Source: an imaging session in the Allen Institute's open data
# One picture, changing cells: how a wandering eye shapes the code in mouse visual cortex

A mouse with its head fixed in front of a screen seems to see the same thing each time a picture is repeated. This mouse did not. When it ran, it held its eye to one side, and when it stopped, the eye swung the other way. Excitatory neurons in its primary visual cortex were sharply sensitive to the difference. A typical strongly responding cell favoured one picture out of eight, and answered it mainly while the eye lay within a window about five degrees wide. One flick of the eye could hand the picture from one cell to another.

These cells therefore look more erratic than they are. Some that seem to be silenced by running, or to acquire a response during the hour, are largely following the eye. Other changes survive when eye position is accounted for: the code is clearer during running, and responses halve after one repetition and fade over the hour.

## The circuit and the experiment

Primary visual cortex (V1) holds a map of the retina. Excitatory cells in its upper layers, layer 2/3, combine input from layer 4 with input from their neighbours and send the result to higher visual areas. Each is driven by particular patterns in a small part of the retinal image, its receptive field. Natural pictures are known to activate only a few of these cells at a time (Yoshida and Ohki, 2020).

Here 172 excitatory cells, 175 micrometres below the surface, were imaged 31 times a second in a four-month-old male mouse. They carried the calcium indicator GCaMP6f, which brightens when a cell fires. Responses are given as percentage brightening.

The mouse had been trained to report changes between pictures. On this day it only watched, with no spout and no reward, and the eight photographs came from a set it had met in just one earlier session. For an hour a picture flashed for 250 milliseconds every 750 milliseconds. Each stayed for a series of about a dozen flashes before another replaced it, giving 359 changes, and 191 flashes were omitted. Five minutes of grey screen came before and after, followed by ten passes of a 30-second film.

Activity began to rise about 50 milliseconds after each flash. It was sparse: on average 2.5 cells produced a detectable calcium event per flash, against 0.7 when the flash was omitted. Most cells (128) distinguished the pictures to some degree, but only 49 brightened reliably by more than 2% on average to any picture. I call these the driven cells. For 45 of them, just one picture reached that level.

All measurements below come from this one session. Eye angles are estimated from the apparent size of the eye and may be too small, so comparisons between them are safer than their absolute values.

## 1. The eye sits to one side during running

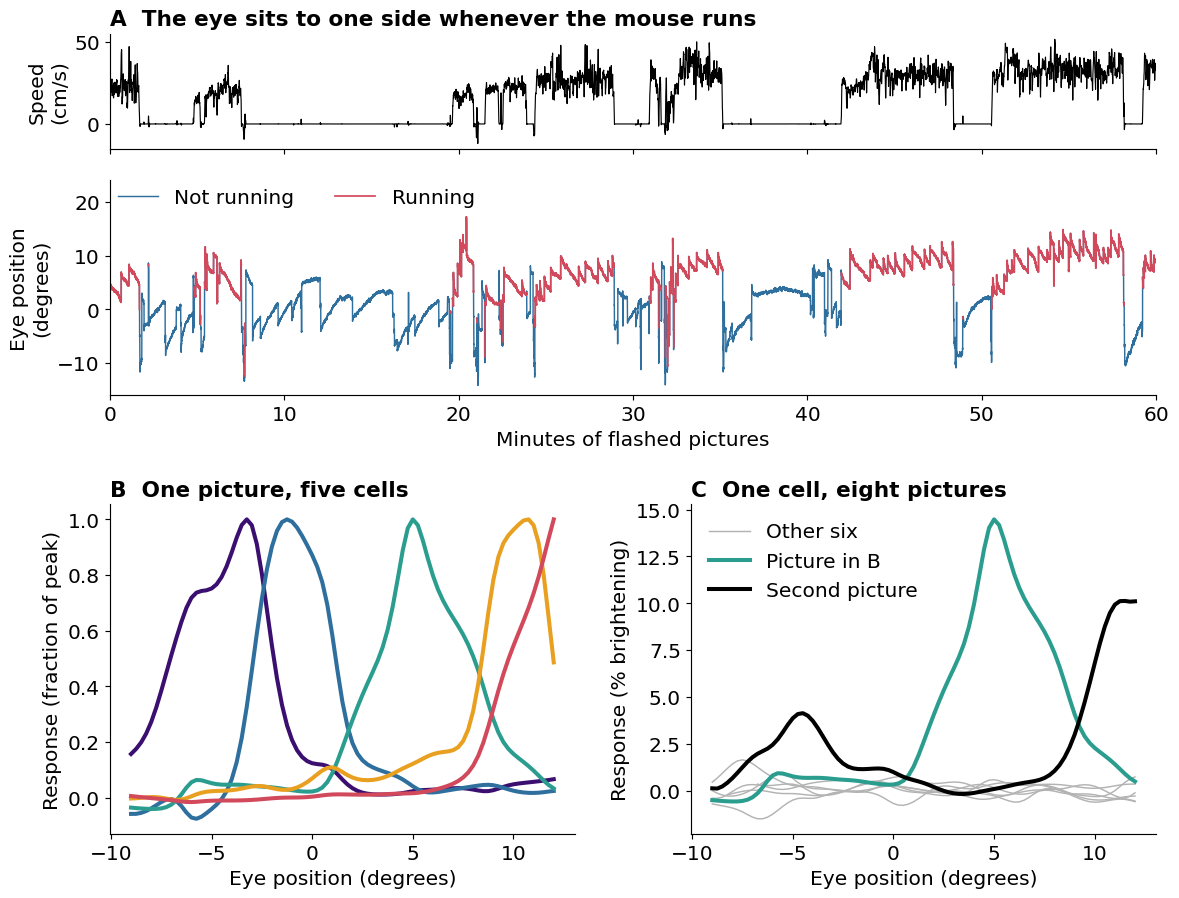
The mouse ran during 51% of flashes, typically at 27 centimetres a second, in bouts lasting up to several minutes. Its eye ranged over about 20 degrees horizontally and hardly moved vertically. During running it lay a median 7.5 degrees from its typical position at rest, which I call zero (panel A). At all ten clear stops it swung back past zero, travelling 12 degrees on average.

The eye made about four saccades, or rapid jumps, a minute, often in clusters. Between them it slid towards a neutral point with a time constant of roughly a minute. During steady running, 69 of 74 saccades threw it outward again, by about 4 degrees, producing a sawtooth.

The slide is what one expects if the brainstem circuit that holds the eye in place is slightly leaky. The one-sided saccades need another explanation. In head-fixed mice, saccades are known to accompany attempted turns of the head (Zahler and colleagues, 2021). My guess is that this mouse kept trying to turn as it ran on its disc. Whatever the cause, running and resting gave the cortex different views of the screen.

## 2. Cells answer a picture within a narrow range of eye positions

Of the 49 driven cells, 45 depended on eye position beyond what running, pupil size and time in the session could explain. So did 120 of all 172 cells, or 102 when only discrete calcium events are counted, although the weakest of these signals may come from surrounding nerve fibres. In the 32 driven cells whose whole window was visible, the response stayed above half its peak over a median of 5 degrees.

Different cells had different windows, and together they covered the eye's range. Panel B above shows five selected cells that answered the same photograph in turn as the eye moved across. About a third of the driven cells also answered a second picture at some eye position. A cell could even change its favourite: the one in panel C preferred one photograph at 5 degrees and another at 11. Averages over the hour hide such responses. At their best eye position, 77 cells reached the 2% level.

For the median driven cell, eye position predicted 14% of the flash-to-flash variation in its response to its best picture, on flashes not used to make the prediction. Running speed predicted 5%, pupil size 3% and elapsed time 2%. Those three together with movement of the brain predicted 12%, and adding the eye raised this to 24%. Most of the variation remains unexplained.

The probable mechanism is simple. The eye slides the photograph across a fixed receptive field, and the cell fires when a suitable edge or texture lands in the right place. A firing threshold would narrow the window further. The alternative is a signal about eye position that turns a cell up or down whatever it sees. That signal should be the same for all pictures, and it was not. During running, the population's response to a given picture revealed where the eye was (correlation 0.65), but the rule that worked for one picture failed for the others (−0.02). Likewise, in 25 cells that answered two pictures at least weakly, the dependence on eye position was repeatable for each picture (0.6) but unrelated between the two (0.0).

One result fits less well. In the few minutes of rest before a grey screen, activity still tracked eye position (0.5, or about 0.35 once small shifts of the tissue were allowed for). This may reflect posture, the edge of the screen or a weak non-visual signal.

## 3. A single saccade hands the picture to other cells

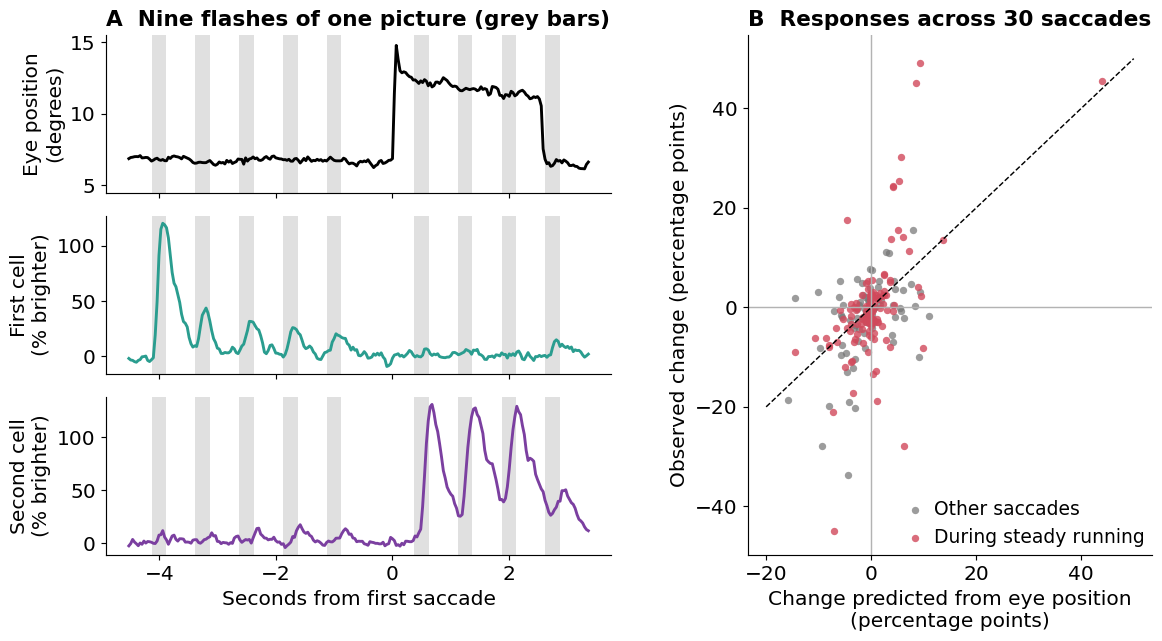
Slow changes in the eye could coincide with slow changes in the brain. Saccades separate the two, because they move the eye between flashes of the same picture.

Panel A shows an especially clear case. One cell answers the picture and adapts. The eye jumps about 5 degrees, that cell falls silent, and a second cell's response grows more than tenfold. When the eye jumps back, the second cell subsides. A flash happened to be omitted just before this saccade, but omissions raised the population's response by only about 40%.

Thirty large saccades fell within a series with steady gaze on both sides. Each cell's dependence on eye position, taken from other parts of the hour, predicted how its response would change (panel B, one point per cell and saccade; correlation 0.55, p < 0.001). The 19 of these made during steady running are the cleanest test. Across them, pupil size typically changed by only about 1% and the tissue barely shifted. Yet 24 of 31 clearly predicted increases occurred, as did 26 of 30 predicted decreases. Neither general arousal nor adaptation would move different cells in opposite, predictable directions.

Saccades also brought a brief burst of their own. Population activity rose two- to threefold for about a second after saccades made during steady running, and it roughly tripled after saccades on the grey screen. Mouse V1 is known to receive a non-visual saccade signal from the pulvinar, a nucleus of the thalamus (Miura and Scanziani, 2022). That input could explain the burst, although the sweep of the scene across the retina or accompanying body movements could too.

## 4. A shift of the eye rewrites much of the population pattern

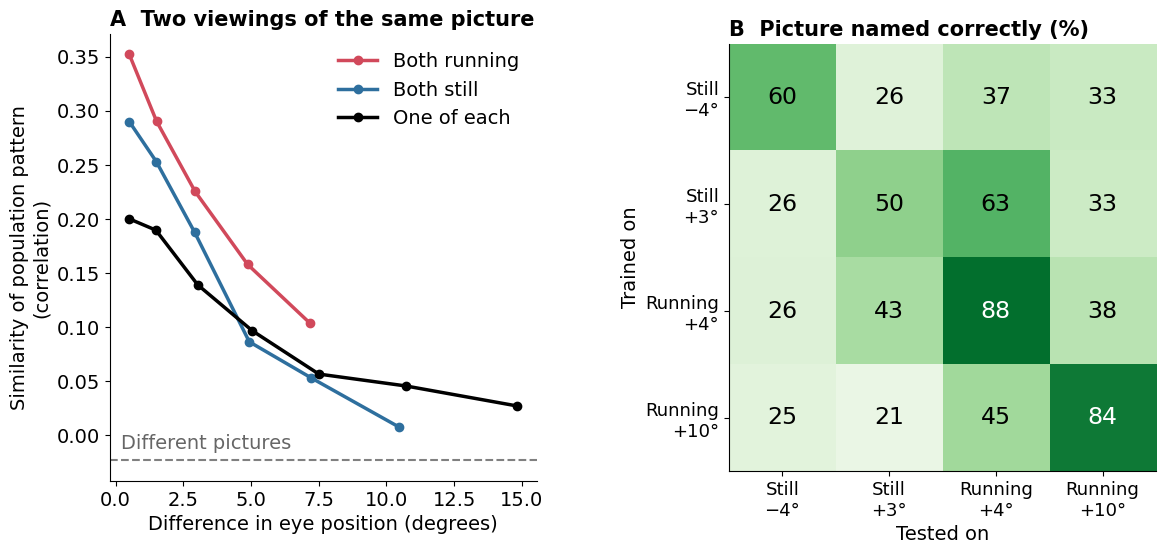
A population might keep a stable signature for each picture even while individual cells come and go. This one kept little. During running, two viewings of the same picture, each averaged over a series of flashes, evoked patterns that correlated at 0.35 when the eye was within a degree of the same place, and at 0.10 when it was 6 to 9 degrees away (panel A). The fall was just as steep for viewings less than ten minutes apart. Of the five cells most strongly activated by a picture, 3.5 on average were the same across other viewings at a similar eye position. Only 1.1 were the same 6 degrees away.

A simple readout, a weighted sum of the cells, named the picture from a single new flash 69% of the time, against 12.5% by chance. Twenty random cells gave 28%, and 80 gave 51%. The ten most informative cells also gave 51%, so a few cells carry much of the message.

A readout learned at one eye position transferred poorly to another (panel B). One trained during running with the eye near 4 degrees scored 88% there, but 38% during running with the eye near 10 degrees. Those flashes also came later, but within the last 18 minutes alone a shift of about 5 degrees still cut accuracy from 75% to 44%. A readout trained at rest near 3 degrees scored 63% during running at almost the same eye position, and only 26% at rest 7 degrees away. Moving the eye disrupted the code more than switching from rest to running did.

The picture's identity was not lost, however. A single readout trained during running at both 4 and 10 degrees scored 84% and 83%, without being told where the eye was. This small patch seems to report local detail on the retina, but a downstream cell could tolerate these shifts by pooling the different cells that answer one picture at different positions.

## 5. Running clarifies the code, and some apparent suppression is the eye

Running is known to increase the visual responses of excitatory cells in V1 (Pakan and colleagues, 2016). Here the average response was only 11% larger during running. Individual cells seemed to split into camps: 20 driven cells responded at least twice as strongly during running, and 13 at least twice as strongly at rest.

The second camp mostly dissolved when running and rest were compared at the same eye positions. Only 5 of the 13 still favoured rest twofold, and 6 now favoured running, although a few barely responded in the narrow range the two states shared. In contrast, 15 of the 20 kept their twofold preference for running. At these shared positions, 40 of the 49 driven cells responded more during running. Several cells that looked suppressed had probably just lost their piece of the picture.

At matched eye positions the population response was 1.5 times larger during running (95% interval 1.2 to 1.9). This figure is fragile. Leaving out the first ten minutes, and the first half minute after each start or stop, reduces it to 1.1 (0.9 to 1.5).

The gain in information was more robust. The picture could be read from 81% of running flashes and 57% of resting flashes, and from 88% against 50% at similar eye positions. The pupil was half as wide again during running, so movement and arousal cannot be separated. A likely mechanism is that the aroused cortex has weaker spontaneous fluctuations, letting a few selective cells stand out. During omitted flashes, the cells were indeed only 40% as active in running as at rest.

## 6. One repetition removes most of the early burst

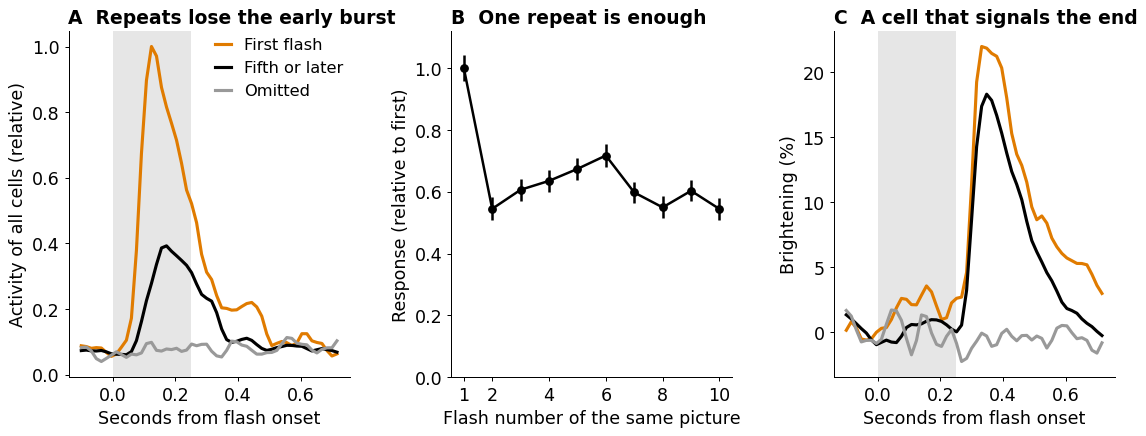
The population's response to the second flash of a picture was 54% of its response to the first, and later repeats stayed between about 55 and 70% (panel B). Of the 49 driven cells, 43 responded more to the first flash than to the fifth and later ones. The first flash's advantage was the same during running and rest, about 1.75-fold. It needed no reward or licking, and changes of picture did not measurably alter running speed.

The loss was deepest at the start of the response (panel A). Between 40 and 140 milliseconds after onset, late repeats evoked 27% as much activity as first flashes. Between 140 and 250 milliseconds they evoked 51%, and just after the picture ended, 64%. First flashes were also easier to identify: 82% correct, against 66% late in a series.

No cell responded significantly to an omitted flash, and new activity during the gap held almost no trace of the missing picture. The next flash, however, evoked 1.4 times the response of the one before the gap. Fast loss, partial recovery after a pause and silence during omissions all fit depression of the synapses that carry each picture. Inhibition recruited by the previous flash could also contribute. These results do not require the cells to predict anything.

Two driven cells behaved differently. Each responded when one particular picture disappeared, reaching half its peak about 60 milliseconds after the screen turned grey (panel C shows one). They hardly adapted, keeping 86% and 104% of their first response. For them, the return to grey probably supplies the preferred change in local brightness.

## 7. Over the hour, some change is the eye and some is not

One cell appeared to learn its picture. Its response grew from 3% in the first quarter of an hour to 33% in the last. But the mouse ran more and faster as the hour passed, and its eye position during running crept from 5 to 9.5 degrees, into this cell's window. On the ten flashes in the first half hour when the eye was already there, the cell responded at 50%, close to its later 65% at that position. Its selectivity had been present early on. Another late-appearing cell, however, did grow at the same eye position, from 12% on six early flashes to 50%.

Behavioural change is known to be able to mimic drift in a neural code (Sadeh and Clopath, 2022), but the eye did not explain all of the slow change here. With the mouse running and the eye in nearly the same place, patterns correlated at 0.42 when less than five minutes apart and at 0.26 when more than half an hour apart. Much of this change came early: without the first ten minutes, the second figure was 0.34. Responses also shrank. For the same picture, running state and eye position, they were 25% smaller in the second half hour (95% interval 14 to 35%), or 16% without the first ten minutes.

The tissue moved as well. Over the first 40 minutes the imaged field slid sideways, while resting brightness rose by more than 5% in a quarter of the cells and fell as much in another quarter, the mark of a shift of focus. Some of the change in pattern may therefore be optical. The shrinkage probably is not, because it was just as large in cells whose brightness held steady. Habituation to these still fairly new pictures is a plausible cause.

## 8. The mouse halts as the film begins, and other cells take over

When the film began, the mouse was running at 38 centimetres a second. It halted within two seconds and stayed still for nine, with its eye swung about 11 degrees away. It then ran through the remaining passes at about 48 centimetres a second.

The cells were 2.6 times as active during the first pass as during later ones. During the halt, their pattern barely resembled later viewings of the same scenes (correlation 0.08, against 0.23 to 0.40 for the other passes). Once running resumed and the eye returned, the pattern was within the usual range (0.26), although activity was still doubled. This happened only once, and it mixes novelty with stopping and arousal. It does fit the suggestion from the flashes that the eye helps select which cells respond, while recent exposure sets how strongly.

Twenty-eight cells followed the film reliably, with a correlation above 0.2 between passes. Only two of them were among the 49 driven by the photographs, where chance would give eight, although 21 distinguished the photographs at least faintly. The shortfall may partly arise because a cell must be active at some point to be detected at all. Even so, many cells that responded only weakly for an hour were capable visual neurons. The likeliest reading is that eight photographs, at the positions this eye visited, rarely put the right feature in their receptive fields.

